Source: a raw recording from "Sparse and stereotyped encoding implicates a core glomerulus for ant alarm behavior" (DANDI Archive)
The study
The authors image odour-evoked calcium in the antennal lobe, the brain's first smell centre, of living clonal raider ants (Ooceraea biroi), giving alarm pheromones, general odorants or paraffin oil (negative control), to ask how alarm pheromones are represented across glomeruli and how alike this is between individuals.

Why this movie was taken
It is one of many trials in the unilateral alarm pheromone set, not chosen for what it shows. A worker 92-99 days into adulthood (ObirOrco-QF2, 15xQUAS-GCaMP6s, ie1-DsRed) received 48% 4-methyl-3-hexanol from 2.3 to 7.3 s. GCaMP6s in olfactory sensory neuron axons brightens as calcium rises. Right antennal lobe; up is lateral, right is anterior, though the picture may be rotated or mirrored. Left panel: fluorescence, dim planes brightened. Right panel: largest dF/F among planes against the first two volumes, black 0% or less to white +216%; falls are not shown, and movement or depth drift can cause speckle, patches or bright edges. Two-photon maximum projection of 8 of 33 planes (35-140 µm deep, 15 µm apart), so depth is lost. 40 frames, about 1.2 s apart, 0-47.18 s; 0.385 µm per pixel. Sideways shifts corrected per plane; bleaching not corrected.

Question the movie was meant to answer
Does calcium in the antennal lobe change around the odour, and if so where, when and for how long?

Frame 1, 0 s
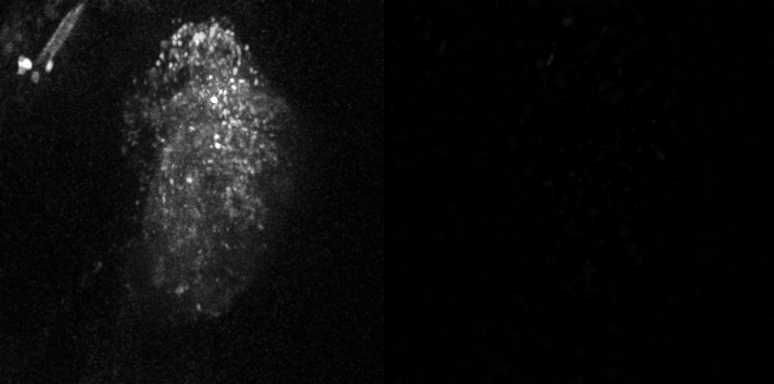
The olfactory sensory neurons of this ant have their cell bodies in the antenna and send axons into the antennal lobe, where they end in glomeruli, compact knots of synapses. Work in ants and other insects indicates that neurons sharing an odorant receptor generally converge on the same glomerulus, and clonal raider ants have about 500 of them. Each receptor works with the co-receptor Orco as an odour-gated cation channel. Odour binding depolarises the neuron, spikes travel down the axon, and calcium enters the terminals to release transmitter onto projection neurons and local interneurons. GCaMP6s, driven here from Orco, reports that presynaptic calcium, so the movie reads the input to the lobe rather than its output.

The alarm pheromone 4-methyl-3-hexanol, arriving at 2.3 s, will test which of these input channels it recruits.

For now the lobe is at rest, before odour. Labelled axons fill an elongated neuropil with diffuse signal and many brighter puncta, densest toward one end, probably axon swellings or terminals; their brightness reflects sensor amount as well as resting calcium, so it does not mark active glomeruli. The dF/F map is almost empty, as expected since this volume helps define the baseline, so it cannot by itself show the neurons are silent.

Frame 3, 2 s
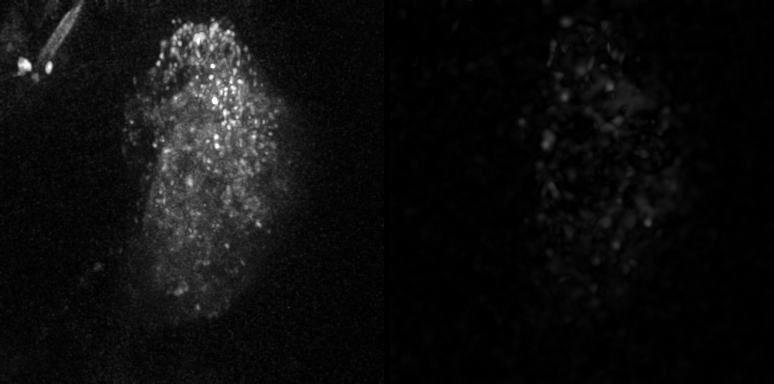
The antennal lobe has just reached odour onset, but its sensory axons do not yet show a clear glomerular response. This volume, at about 2.4 s, comes roughly 0.1 s after the 4-methyl-3-hexanol command. Odour must still reach the antenna, open receptor-Orco channels and drive spikes to the terminals, and GCaMP6s itself takes a few hundred milliseconds to brighten, so at most the earliest calcium entry could be caught here.

The map now carries faint rises scattered along the lobe, mostly small spots plus weak, broader haze on the flank opposite the isolated bright structures. Meanwhile the axonal puncta have changed their pattern, some appearing and others fading, which suggests the brain shifted slightly in depth and would create such spots without calcium. The haze might be beginning presynaptic input, as it is wider than a displaced punctum, but it must grow and hold its place in later volumes to count as a response.

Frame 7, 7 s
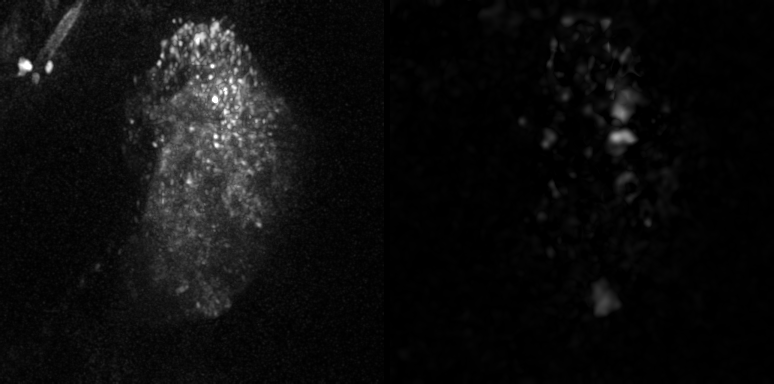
Sensory axons in a few small territories are now loading calcium, the first convincing response to 4-methyl-3-hexanol. One compact patch, about a third of the way along the lobe from its punctate end, appears weakly by 4 s, then strengthens at every volume while holding its place, as expected if one glomerulus is receiving sustained spikes from its neurons. A larger patch at the lobe's opposite end is just visible at 6 s. By 7 s, as the odour ends, it is clear, and a neighbour on the first patch's punctate side and a faint partial ring on its other side have joined.

This stagger exceeds one volume's scan time, so scanning order alone cannot explain it. It could mean that receptors differ in sensitivity, but in another trial of this odour in the same ant the first patch came last and weakest, so the order is not a fixed property of these inputs. Small brain shifts may change which terminals lie in an imaged plane.

The haze at 2 s flickered rather than growing steadily, so it was probably not early input. A spot on the other flank persists from before any likely response, suggesting displacement. Most of the labelled lobe shows no comparable rise, so visible recruitment is sparse.

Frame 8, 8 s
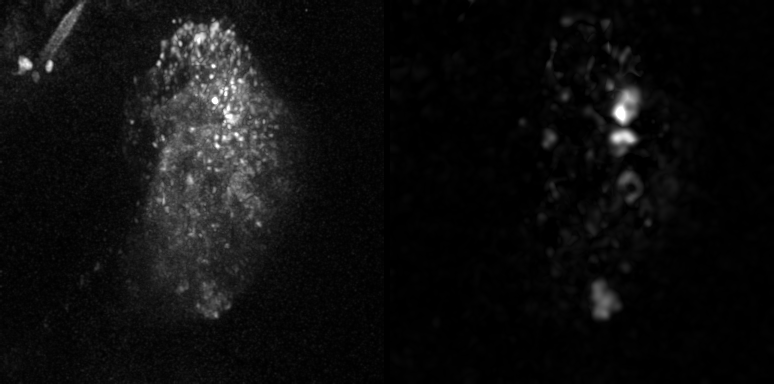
The sensory axons are still gaining calcium about 1.2 s after the odour command ended, and the ranking of the inputs has changed. The neighbour on the punctate side of the first patch rises most steeply and now overtakes it, with a matching brightening in the raw fluorescence; its brightest spot reaches the map's ceiling of +216%, so only the raw signal can show further gains there. The first patch gains less. Odour lingering in the airstream or sensilla probably keeps these neurons firing, while slow GCaMP6s adds lag.

The partial ring strengthens in place and nearly closes, and the patch at the lobe's far end almost doubles, as the ring does. That makes presynaptic calcium likelier than drift for both. In some insects, sensory terminals crowd a glomerulus's outer shell, which could explain the dark centre, although high resting fluorescence there would also lower dF/F.

The spot on the other flank brightens only a little, far less than the four inputs, which again favours displacement. Recruitment remains sparse: the clear gains come from inputs already active, rather than from spread across the lobe.

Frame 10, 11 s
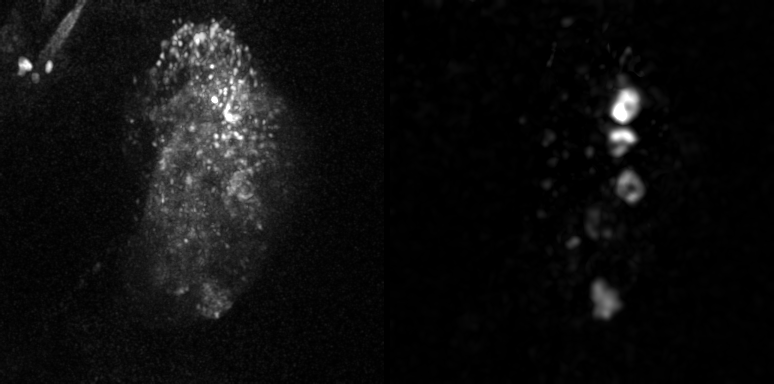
Sensory axon calcium is reaching its peak in three of the four inputs, while the ring is still loading. Most of the remaining gain comes by 9.7 s, about 2.4 s after the odour command ended; over the next volume the first patch levels off, its punctate-side neighbour stays level and the far-end patch slips back. The neighbour's bright half is at the map's ceiling, but its raw fluorescence also peaks at 9.7 s, so the plateau is real. Its weaker half has filled in around a dimmer centre. Lingering odour or prolonged receptor firing probably drove these axons past the command, and now roughly balances calcium clearance.

The ring closes and doubles over the two volumes, and its outline now appears in raw fluorescence. A shell of active terminals thus becomes likelier, and a brightly labelled resting core less so.

Scattered speckle and the opposite-flank spot fade together by 11 s, suggesting the brain is settling back towards its baseline position. The inputs hold or grow despite this, which strengthens the case for calcium. A small compact spot between the ring and the far end brightens abruptly at 9.7 s and holds, beside a fainter patch; they may be late, weak inputs, but must persist to count.

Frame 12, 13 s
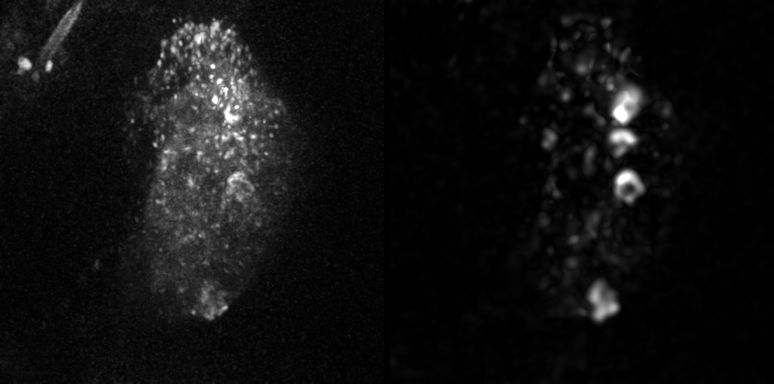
Sensory axon inputs now diverge about 6 s after the odour command ended: the two strongest have stopped gaining calcium, while the ring still climbs. The first patch holds level and its punctate-side neighbour dims slightly, as expected if firing is waning and terminals are clearing calcium about as fast as it enters. The ring brightens at both volumes, first while speckle is still low, and most on its punctate side, so its neurons may respond more slowly or for longer.

The far-end patch slips a little, then brightens abruptly at 13 s. That step, and part of the ring's last gain, coincide with speckle spreading over the whole lobe and rearranged axonal puncta, so a brain shift probably contributes. The opposite-flank spot brightens with the speckle, again favouring displacement.

The small spot between the ring and the far end keeps its place and most of its brightness. As a much stronger patch appears at the same site in another trial of this odour in the same ant, it is probably a fifth, weak input; the fainter patch beside it breaks up among the speckle. A new elongated spot emerges in mid-lobe, where a bright swelling also appears in raw fluorescence, so it is more likely a displaced axon than an input.

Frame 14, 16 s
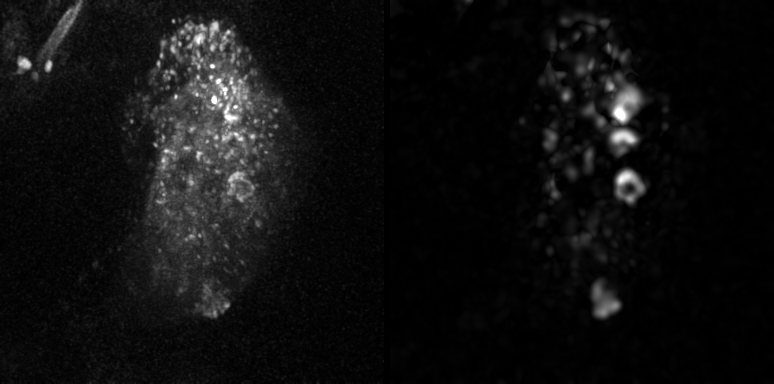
The responding sensory axons are now past their peak, and calcium is beginning to fall at all four main inputs, though each stays well above baseline about 8.4 s after the odour command ended. The far-end patch drops first and fastest, within one volume, then levels off. The first patch and its punctate-side neighbour dim gradually, while the ring holds briefly before its brighter, punctate side fades, leaving a more even shell. The small spot between the ring and the far end also weakens. Firing is probably waning, so pumps and exchangers now clear calcium faster than it enters, with slow GCaMP6s stretching the decline; bleaching may add a little.

The far-end drop coincides with fading speckle in that half of the lobe, which supports movement as part of its jump at 13 s. Speckle and the opposite-flank spot persist nearer the punctate end, suggesting the brain remains displaced there. The ring keeps its shape and place despite this, which supports a real shell of active terminals.

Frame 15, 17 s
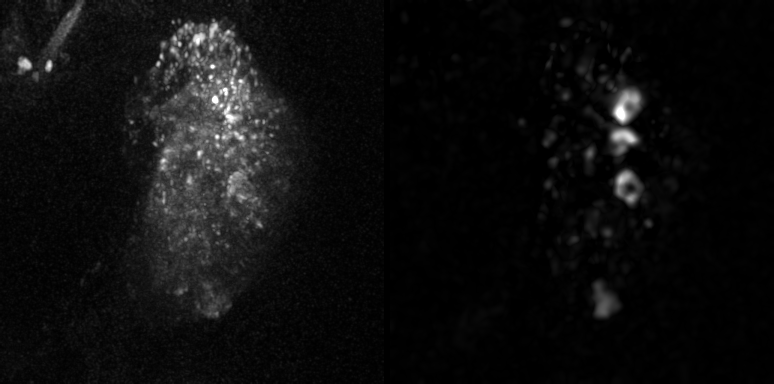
Calcium in the sensory axon terminals keeps declining, with all four main inputs still above baseline about 9.6 s after the odour command ended. The far-end patch loses the most, about a third, and the ring about a fifth, chiefly on its brighter, punctate side. The first patch dims slightly, and the punctate-side neighbour keeps its brightest spot, in raw fluorescence as well as in the map. Residual firing in these neurons, calcium clearance and GCaMP6s unbinding probably set the slow decay of the first patch and its neighbour.

Meanwhile speckle and the opposite-flank spot fade sharply around the punctate end, and more weakly at the far end, so the brain is probably moving back toward its baseline position. Part of the loss in the ring and far-end patch may therefore be positional. The four inputs outlast this change, which separates their calcium signal from displacement.

With less haze around it, the neighbour now stands out as a lopsided shell around a dim centre. The first patch remains a crescent with a weaker far side. Shell-like terminal layers may therefore be shared by several of these glomeruli, although uneven resting fluorescence could also shape the map. No new input appears convincingly.

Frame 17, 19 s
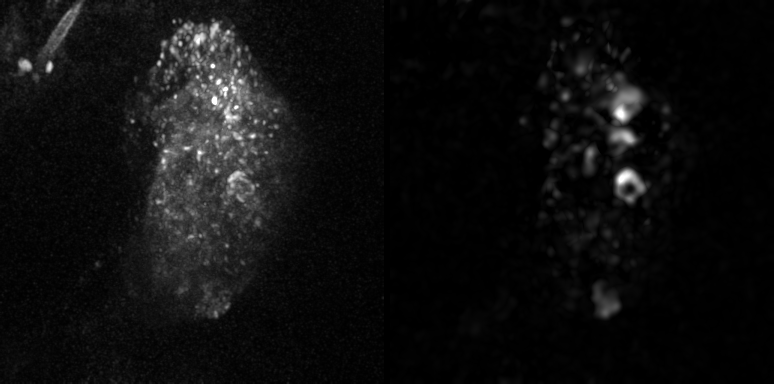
Calcium in the sensory axon terminals is still draining about 12 s after the odour command ended, most clearly in the first patch. That patch dims at both volumes, by about a fifth in all, and its punctate-side neighbour by about a tenth. Their fall begins at 18 s while the lobe is still calm, so clearance explains it better than movement. The ring, by contrast, holds level at 18 s, when it is still as bright as in the calm volume at 11 s although the first patch has lost about a quarter since then. This favours a slower time course in the ring's neurons.

At 19 s renewed brain movement complicates the picture. The ring brightens on its punctate side and the neighbour's shell blurs into haze. A fresh burst of firing in the ring's neurons alone seems unlikely: speckle returns over the lobe, the opposite-flank spot strengthens and axonal puncta rearrange in the same volume. The ring also sharpens in raw fluorescence, as if more of its labelled shell had moved into an imaged plane.

The far-end patch brightens, then dims with the movement, and no new input is convincing. All four remain above baseline, so the response clearly outlasts the odour command.

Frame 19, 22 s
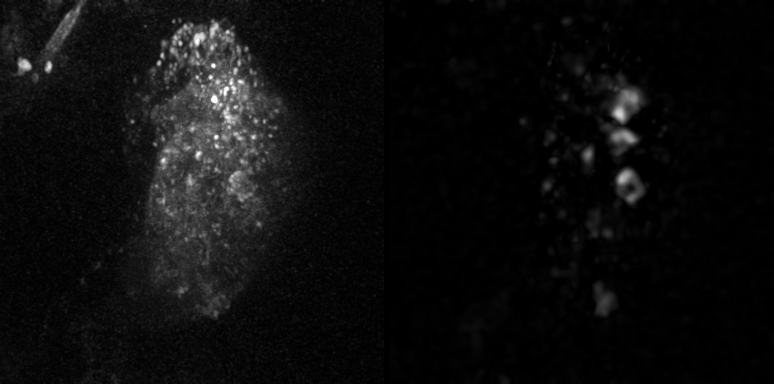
Calcium in the four sensory axon inputs remains above baseline about 14.5 s after the odour command ended, and a return of the brain toward its earlier position makes their decline easier to read. The inputs change little for one volume. The ring then dims sharply, by about a third and most on its punctate side, and fades in raw fluorescence as speckle around the punctate end drops. Clearance by pumps and exchangers should be more gradual, so much of this step probably undoes the displacement at 19 s.

The far-end patch loses as large a share, also within that volume, so its step is probably partly positional too. The punctate-side neighbour loses some of its brightest spot and again shows a dim centre, while the first patch dims by about a sixth. Both fit slow clearance, perhaps with residual receptor firing, though position still contributes.

The opposite-flank spot fades with the speckle, whereas the elongated mid-lobe spot shortens but stays bright. The faint patch between ring and far end is visible again in its earlier place. It has shown mainly in calm volumes, so it may be a weak input that only then lies in an imaged plane, or simply displaced axons.

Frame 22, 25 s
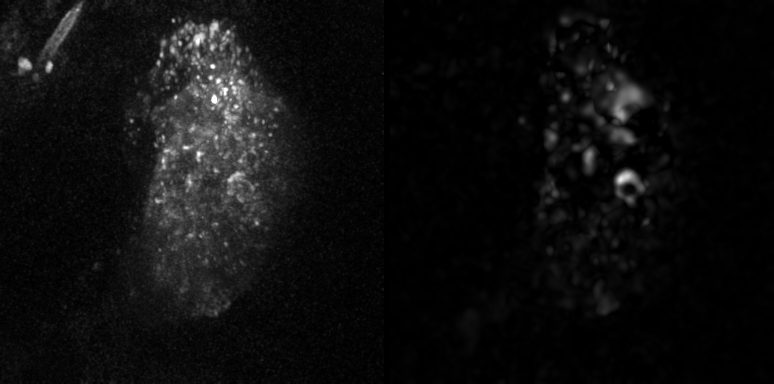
Sensory axon calcium is probably still draining from the responding terminals about 18 s after the odour command ended, but another brain displacement now mixes with that decline. The first patch and the brightest spot of its punctate-side neighbour dim, and the far-end patch fades toward the surrounding speckle. All three losses fit waning firing and clearance, though the far-end input's may be partly movement, since speckle rises around it as it weakens.

The ring brightens again on its punctate side while its centre darkens. This is its third such gain alongside spreading speckle, so repeated shifts of one labelled shell through the imaged planes explain it better than repeated firing. The dark core may have dropped to or below baseline, which the map cannot distinguish.

The neighbour's surrounding haze swells, shrinks and swells again within three volumes, too erratic for terminals simply clearing calcium. The faint patch seen at 22 s breaks up, so it remains unproven as an input, and the opposite-flank spot persists.

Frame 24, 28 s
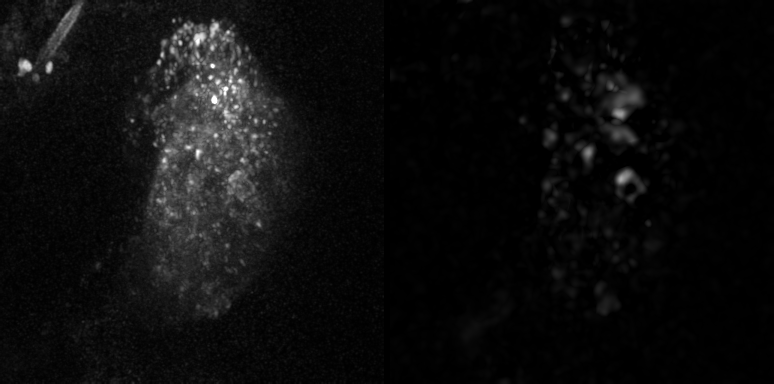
Calcium in the responding sensory axons is still above baseline about 20.5 s after the odour command ended, but all four inputs now decline. The ring loses most, about two fifths over both volumes and lastly on its far side, while keeping its dark core. This fits extrusion from a shell of terminals, though speckle falls at the same time, so movement probably contributes. The punctate-side neighbour's broad haze collapses within one volume as speckle falls, then barely changes. That loss is too abrupt for clearance alone, so the haze was largely displacement. The neighbour's compact spot, on the side facing the first patch, dims far less and is probably the better guide to its remaining calcium.

The first patch dims steadily, by about a quarter in all, a more gradual course that suits clearance. The far-end patch re-emerges from the speckle before weakening again, so its apparent loss at 25 s was partly positional.

The opposite-flank spot fades only partly, and the elongated mid-lobe spot shortens but is now brighter than the first patch, so some displacement probably remains. No new input appears.

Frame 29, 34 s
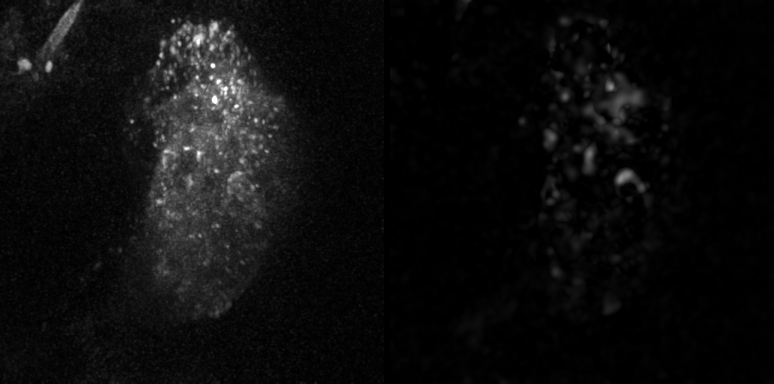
Calcium in the responding sensory axons is approaching baseline at three of the four inputs about 26.5 s after the odour command ended, while part of the ring still holds a clear signal. The first patch changes little at first, then fades into the surrounding haze. The far-end patch shrinks unevenly to a faint wedge. Both losses fit receptor firing having largely stopped while terminals extrude calcium, with bleaching possibly adding some.

The ring stays closed until about 31 s, then loses its far side within one volume and remains an open arc. Its weaker terminals may have reached baseline first, but the abrupt step, together with returning speckle and puncta, suggests that this side also shifted relative to the imaged planes.

The punctate-side neighbour's compact spot dims slowly, then nearly merges with its haze in the last volumes as a punctum beside it brightens. That spot is therefore a less reliable guide to calcium than I proposed at 28 s. The opposite-flank spot persists, so displacement remains, and no new input is convincing.

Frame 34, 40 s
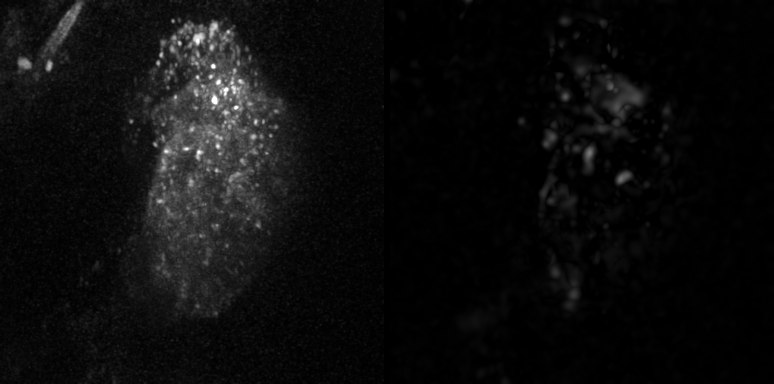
Little sensory axon calcium can now be attributed to the odour with confidence, about 33 s after the command ended. The ring keeps its arc until 36 s, then shrinks within one volume to a compact spot on its punctate side, which holds nearly level. Speckle falls in the same volume, so a shift of the shell through the imaged planes probably accounts for much of this step. The remnant may be terminals still clearing calcium, but it is now no brighter than the displacement-related spots on the other flank.

The far-end patch flares at 36 s as the lobe's rim brightens in raw fluorescence, then vanishes while a different patch emerges beside it. Such a jump suggests a moving edge rather than renewed firing, so that input's fading at 34 s is also weak evidence for clearance.

The punctate-side neighbour's haze fragments, dims and swells again, whereas the first patch remains indistinct. No convincing input returns.

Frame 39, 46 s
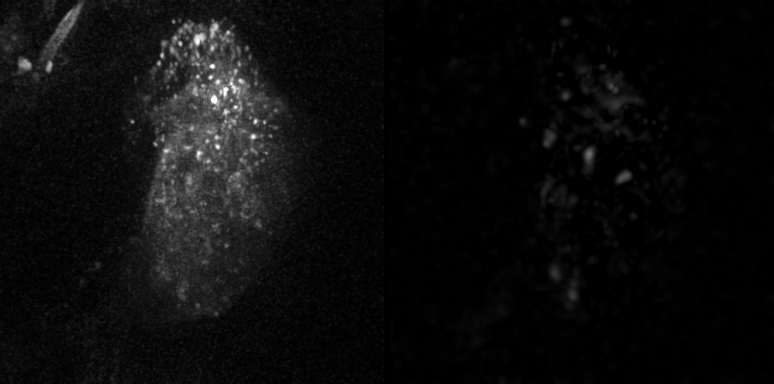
The responding sensory axons have lost most of their odour-evoked calcium about 39 s after the command ended, and the brain's latest excursion helps show it. From 41 to 44 s speckle spreads and puncta line up beside the punctate-side neighbour, but the ring regains only a short tail on its compact spot, although its arc is visible in raw fluorescence. Similar shifts at 13, 19 and 25 s brightened much more of the ring, so its terminals have probably extruded calcium as receptor firing ended, with bleaching perhaps contributing.

The speckle then fades, leaving the neighbour's haze as faint streaks and the first patch indistinct. The far-end rim flares for one volume at 44 s, again like a moving edge. The ring's spot loses about a fifth as the speckle falls, then holds, so it may be residual calcium or fixed displacement, like the persistent spots in mid-lobe and on the opposite flank.

Overall, 4-methyl-3-hexanol recruited a few inputs that outlasted the command by many seconds; movement leaves their exact duration uncertain.

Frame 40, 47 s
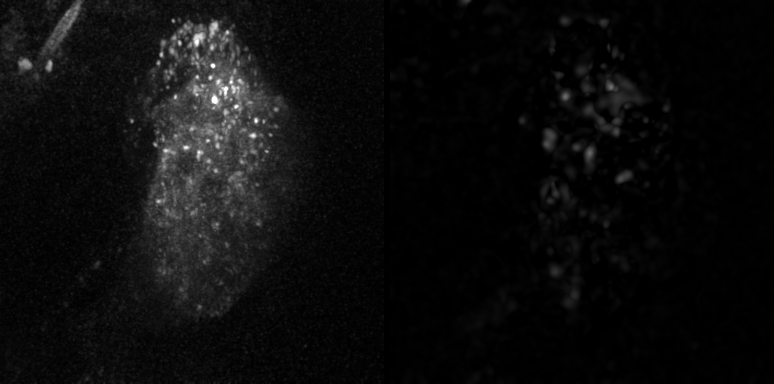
The sensory axons show no renewed odour response in this last volume, about 40 s after the command ended. The punctate-side neighbour's haze refills into a wedge within one volume, but spots brighten around it and across much of the lobe at the same time, so the brain has probably shifted again rather than its neurons firing. A faint loop enclosing small spots also sharpens on the lobe's flank, as it did when speckle spread from 41 to 44 s; recurring with the speckle, it is more likely displaced axons than a newly recruited glomerulus.

The ring's compact spot dims slightly and its shell does not return, which again fits terminals that have largely cleared their calcium. The first patch stays indistinct, and the far-end rim changes little.

The secure result is sparse presynaptic input from 4-methyl-3-hexanol that began during the odour and outlasted it. Full recovery cannot be shown, because displacement is still present and falls below baseline are hidden.

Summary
Olfactory sensory neurons carry odour signals from the antenna to glomeruli in the antennal lobe. There, spikes admit calcium into their axon terminals, which GCaMP6s reports. At 0 s the map is nearly empty by construction, and at 2 s the axons show no convincing response. After 4-methyl-3-hexanol arrives, one patch appears weakly by 4 s. By 7 s three more have joined it: a punctate-side neighbour, a ring and a far-end patch; a small, weaker spot follows at about 10 s. The first patch and its neighbour rise until about 10 s, some 2-3 s after the command ends, then level off, while the ring climbs to about 13 s. Decline shows from about 16 s, probably as firing wanes and pumps and exchangers remove calcium, with lingering odour and sensor kinetics slowing it. The first and far-end patches approach baseline by about 34 s. The ring shrinks to a spot by 40 s, and no shell remains at 47 s. Repeated brain displacement distorts this decay, especially at 13, 19 and 25 s, and bleaching may add to it.

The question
Partly answered. Calcium does rise around the odour, in four small territories about 10-13 µm across, probably with a weak fifth, while most of the labelled lobe shows no comparable increase. Such sparseness fits other work in this ant, where only a few of about 500 glomeruli respond to related alarm pheromones (PMC11265976). Frames from 4 to 11 s show the rise best, because the patches grow in place, and at 11 s they stand out while speckle is low. The neighbour's peak is unknown, because it exceeds the map's +216% ceiling. The response clearly outlasts the command, and frames at 16-28 s still show raised signal. Its end is uncertain: movement mimics gains and losses, and falls below baseline are hidden. A second trial of this odour in the same ant lit the neighbour, ring, far-end patch and small-spot site again, which argues against chance movement. Without a paraffin oil control, neither trial can establish that the pheromone, rather than airflow or solvent, caused the rise.

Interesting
First, the ring keeps a dark core, clearest at 11 and 19 s, and the neighbour has a dim centre. Sensory terminals may crowd a glomerular shell, leaving the core to other neurons. Moderately sure for the ring; high resting fluorescence or displacement could contribute. Finer z-stacks with a synaptic label would test this.

Second, the first patch, its neighbour and the ring form a row along the lobe's long axis, about two thirds of the way across it, with the far-end patch roughly in line. Glomeruli with related receptors may cluster there. The row is clear, but its meaning is a guess, since depth is lost in the projection. Registering responses to a three-dimensional atlas across ants, then mapping receptors, would test it.

Third, the inputs differ in timing and outlast the command by many seconds. In calm volumes the ring keeps its signal at 18 s while the first patch has lost a quarter, and in the second trial it again outlasted the neighbour and far end, so I am moderately sure it decays later. The order of onset is less secure: the first patch led here but came last and weak in that trial. In flies, some sensory axons also hold calcium after an odour ends (PMC5960692). Measuring odour delivery alongside antennal recordings, varying concentration and scanning faster would separate receptor properties from lingering odour.

